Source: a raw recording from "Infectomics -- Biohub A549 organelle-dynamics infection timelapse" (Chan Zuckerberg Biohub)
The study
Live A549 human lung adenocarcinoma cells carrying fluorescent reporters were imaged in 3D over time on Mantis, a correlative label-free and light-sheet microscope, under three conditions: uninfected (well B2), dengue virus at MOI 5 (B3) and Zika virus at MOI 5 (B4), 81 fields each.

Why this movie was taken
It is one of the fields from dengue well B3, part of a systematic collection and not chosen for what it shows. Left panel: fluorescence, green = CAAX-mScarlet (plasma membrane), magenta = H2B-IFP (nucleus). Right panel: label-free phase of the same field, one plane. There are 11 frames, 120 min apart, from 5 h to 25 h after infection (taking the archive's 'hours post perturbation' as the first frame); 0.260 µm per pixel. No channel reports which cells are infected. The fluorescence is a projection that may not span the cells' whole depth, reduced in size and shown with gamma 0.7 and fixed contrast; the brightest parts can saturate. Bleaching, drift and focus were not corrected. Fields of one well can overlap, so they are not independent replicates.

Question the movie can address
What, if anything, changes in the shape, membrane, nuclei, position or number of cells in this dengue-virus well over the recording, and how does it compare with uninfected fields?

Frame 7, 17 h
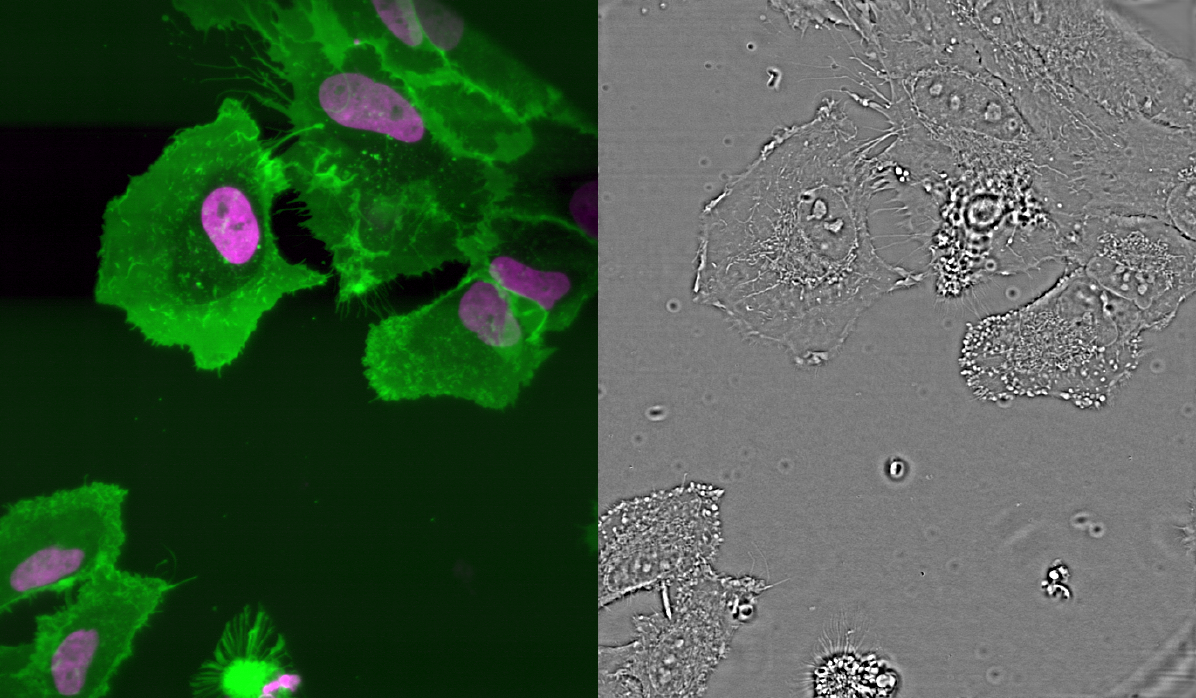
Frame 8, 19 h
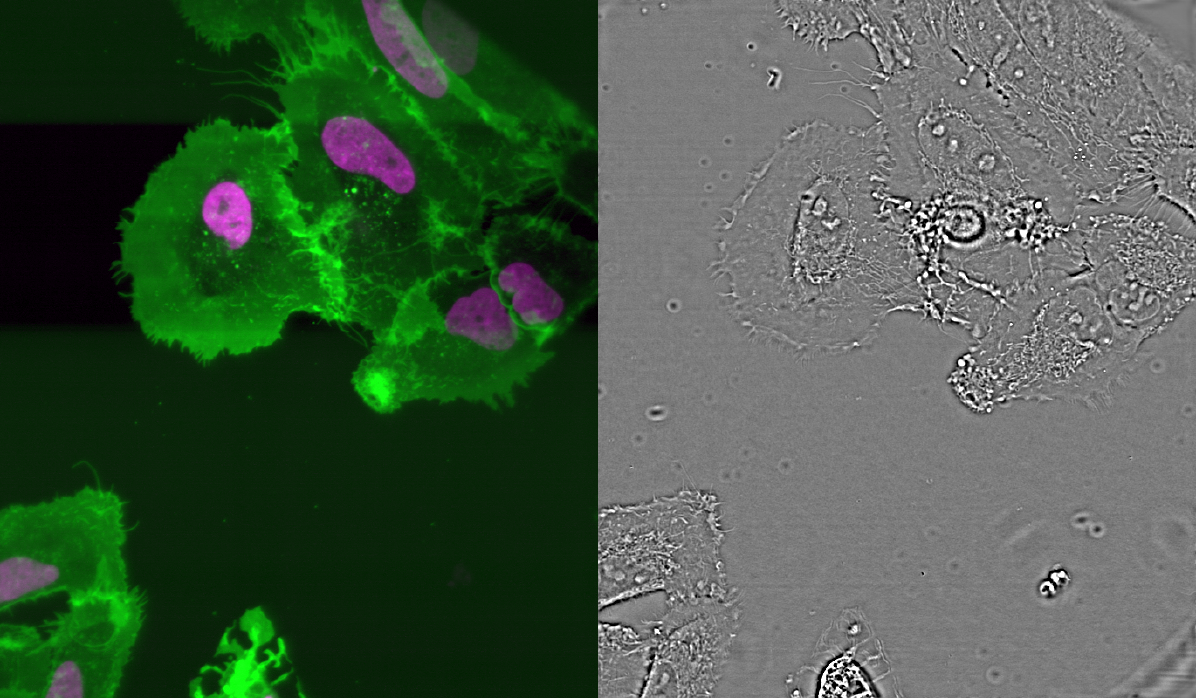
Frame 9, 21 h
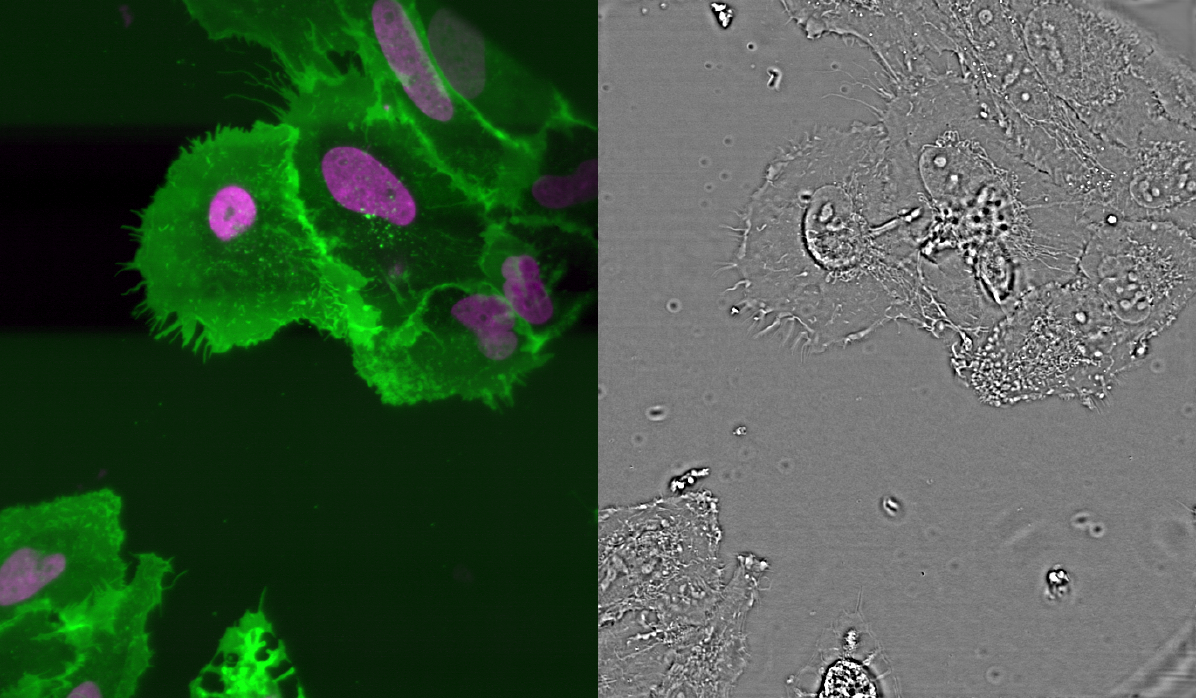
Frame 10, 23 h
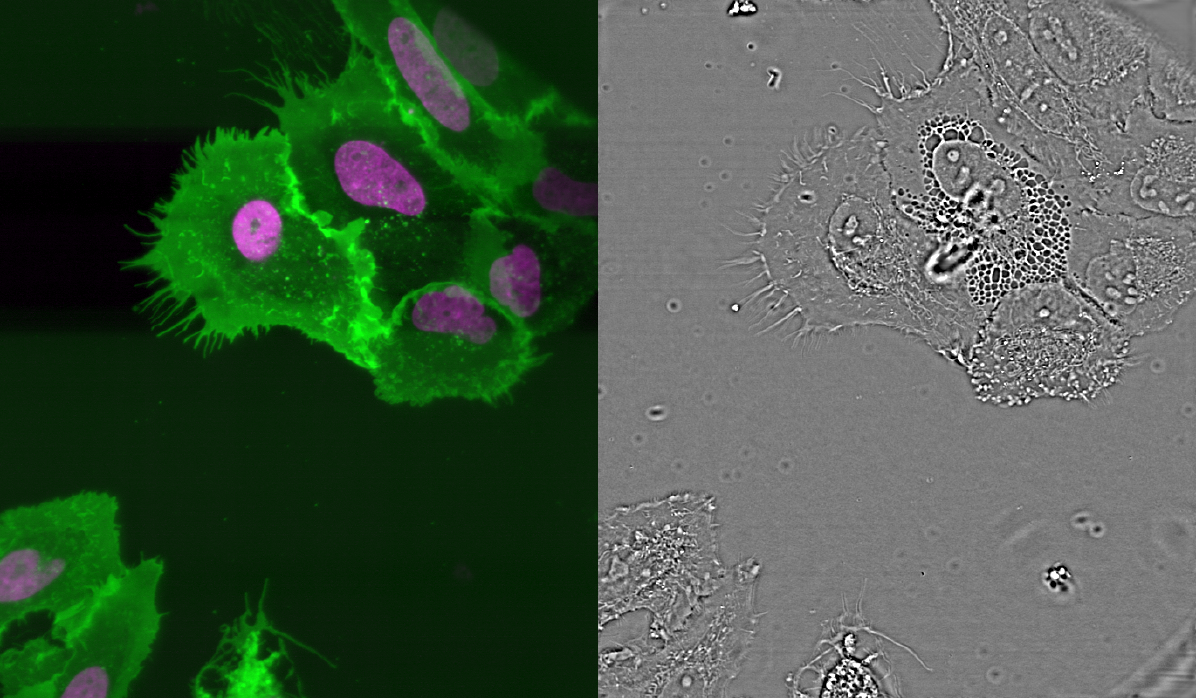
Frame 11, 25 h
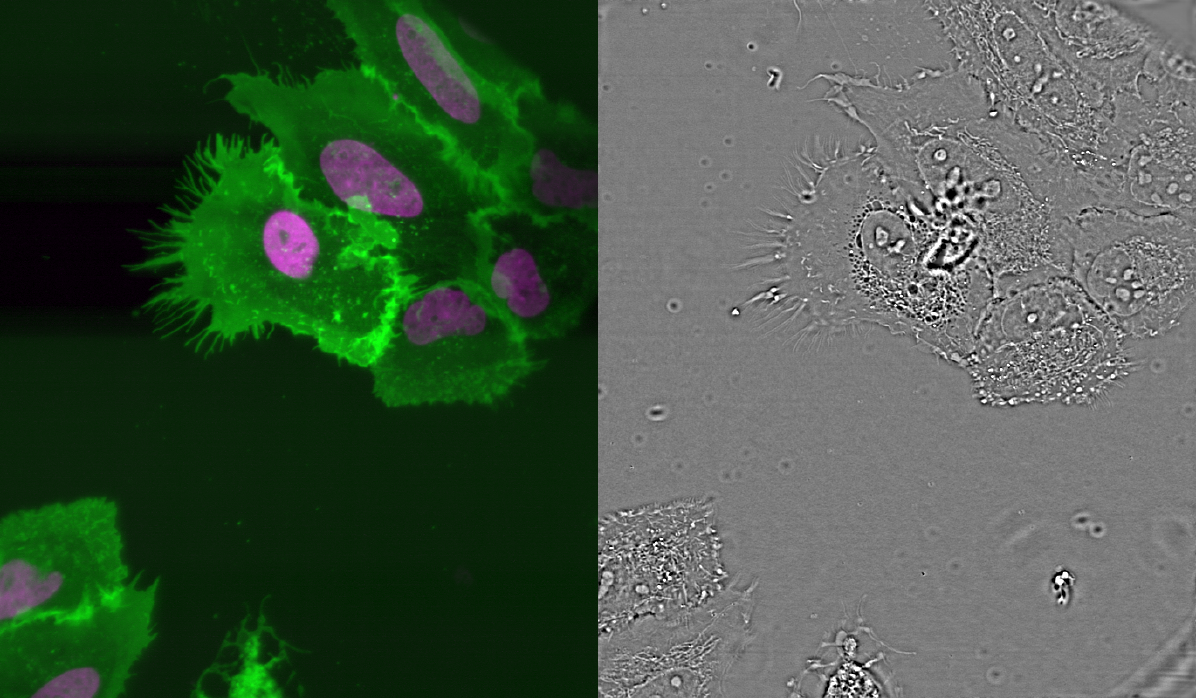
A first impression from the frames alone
Vacuolation appears to pass from one cell to its contacting neighbour. At 23 h the large cell is full of coarse vacuoles while the former spindle cell is not. At 25 h the large cell has nearly cleared and the former spindle cell has a finer foam around its nucleus and toward the shared seam. The sequence is visible. A causal link is inference: it could be cell-to-cell spread of a trigger (virus, corpse cargo, a junctional signal), or two independent responses with different delays.

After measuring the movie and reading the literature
Short-lived vacuoles in two touching dengue-well cells
In a dengue-exposed well, one cell filled with bubble-like vacuoles and lost them within two hours while a touching cell then developed finer ones, but this is a single pair, and in another field two cells not visibly touching had vacuoles at the same time, so passage from cell to cell is not shown.

The tests that passage between cells needs could not be run: infection status, finer sampling, other focal planes and contact statistics. The claim rests on 1 pair of cells, and 0 of 5 other movies repeats it.

The order itself is visible. At 21 h the large cell A has an ordinary perinuclear network apart from a few small swellings. At 23 h the zone is packed with closed, dark-lumen vacuoles, median 1.3 µm, and at 25 h a network is back. The former spindle cell B keeps its network at 23 h and has finer foam at 25 h. The perinuclear share in compact dark holes is 0.025, 0.099, 0.027 for A and 0.010, 0.027, 0.041 for B at 21, 23, 25 h. A at 23 h is the highest of 890 nucleus-frames. B stays below the uninfected maximum of 0.057 and rests on its appearance.

Five cells in 3 of 3 dengue fields show such vacuoles, all at 23 or 25 h; 3 of 5 exceed the uninfected maximum. None was seen in 2 uninfected fields or 1 Zika field. All 3 cells that can be followed had cleared by the next frame. In B3_007003 two vacuolated cells about 77 µm apart, without visible direct contact, appear in the same frame. Contact between vacuolated cells is therefore probably not needed, though both border a third cell. A's other visible touching neighbours show no foam by 25 h.

The best account, inferred, is short-lived swelling of an internal compartment in individual cells. CAAX does not outline the vacuoles, which does not identify the compartment. The main rival is the dead cell lying on A and against B; 3 of 5 vacuolated cells touch a corpse, and a fourth may touch a dying cell. The nearest opened paper, on BK polyomavirus, describes late reversible vacuoles mainly beside lysed cells (PMC11581322). Dengue-induced vacuoles are known too (PMC5342458). What remains is the fast fill-and-clear cycle in dengue-exposed cells, 3 cells, not found in seven searches.

Could the processing produce it? The fluorescence projection cannot, because the vacuoles are in the label-free panel. That panel is one plane of a reconstructed volume: reconstruction is unlikely to draw closed walls in single cells among normal neighbours, but one plane could miss foam in B at 23 h, or remaining foam in A at 25 h. Two-hour sampling could hide overlap, so simultaneous onset with different durations is not excluded. A dengue effect is not established: one well per condition and no infection readout.

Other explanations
1. Triggered by a dead cell or what it releases: about 27%. For: the corpse of a cell that collapsed by 15 h lies on A and against B; the B3_004006 cell abuts a corpse, so 3 of 5 vacuolated cells touch one; polyomavirus precedent (PMC11581322). A fourth, the upper B3_007003 cell, touches a bright green clump with a small nucleus that may be a dying cell. Against: the central B3_007003 cell touches no visible corpse; about 8 h pass between the collapse and A's foam.
2. Passage from A to B by contact: about 8%. For: order and shared border. Against: 1 pair; 2 h sampling; A's other visible touching neighbours show no foam by 25 h; two cells not visibly touching are vacuolated at once elsewhere.
3. Transient osmotic, medium or light stress unrelated to virus: about 8%. For: fast reversal and clustering at 23-25 h. Against: most cells in the same frames are normal; 0 of 2 uninfected fields. A stress in this well only is not excluded.
4. Focus or reconstruction artefact: about 2%.
Judgements, not computed.

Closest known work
PMC11581322 (opened at passages; nearest): BK polyomavirus in kidney epithelial cells. Same: transient, reversible vacuolation in a fraction of cells, with a late wave mainly in direct neighbours of lysed cells, by time-lapse. Differs: DNA virus, other cell type, endolysosomal vacuoles, lasting hours to about a day, and the neighbour is a lysed cell, not a vacuolated one.
PMC5342458 (opened at passages): review. Same: dengue and West Nile virus induce vacuoles, presumably from endoplasmic reticulum; transient osmotic vacuolation is a known class. Differs: infection vacuoles are mostly described as irreversible (SV40 early vacuoles excepted).
Not opened, abstracts only: PMC8121593 (dengue, vacuolated monocytic cells), PMC9640912 and PMC10754076 (live endoplasmic reticulum remodelling in flavivirus infection), PMC7697661 (vacuoles in Zika-infected neural progenitors).
Left as new: only that dengue-exposed A549 cells can fill and clear between frames 2 h apart (3 cells), which I did not find in these searches.

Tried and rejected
Focus loss in A: unlikely, nuclei, nucleoli and network are sharp in both frames. Repeated frames: rejected. High-scoring uninfected cells (B2_008003 at 23 h, 0.057 and 0.047): viewed, compact rough cells with bright granules, not foam. Zika hits up to 0.049 at 25 h were seen only in the overview, not enlarged. The cluster detector finds A (42) but not B (9; uninfected maximum 13), so its nulls do not exclude fine foam. Contact statistics: not run, one pair has no power. Further movies refused at the limit. Folder 'other8' was present but not opened by me; my script measured it in a check, its identity is unverified and it is not counted.

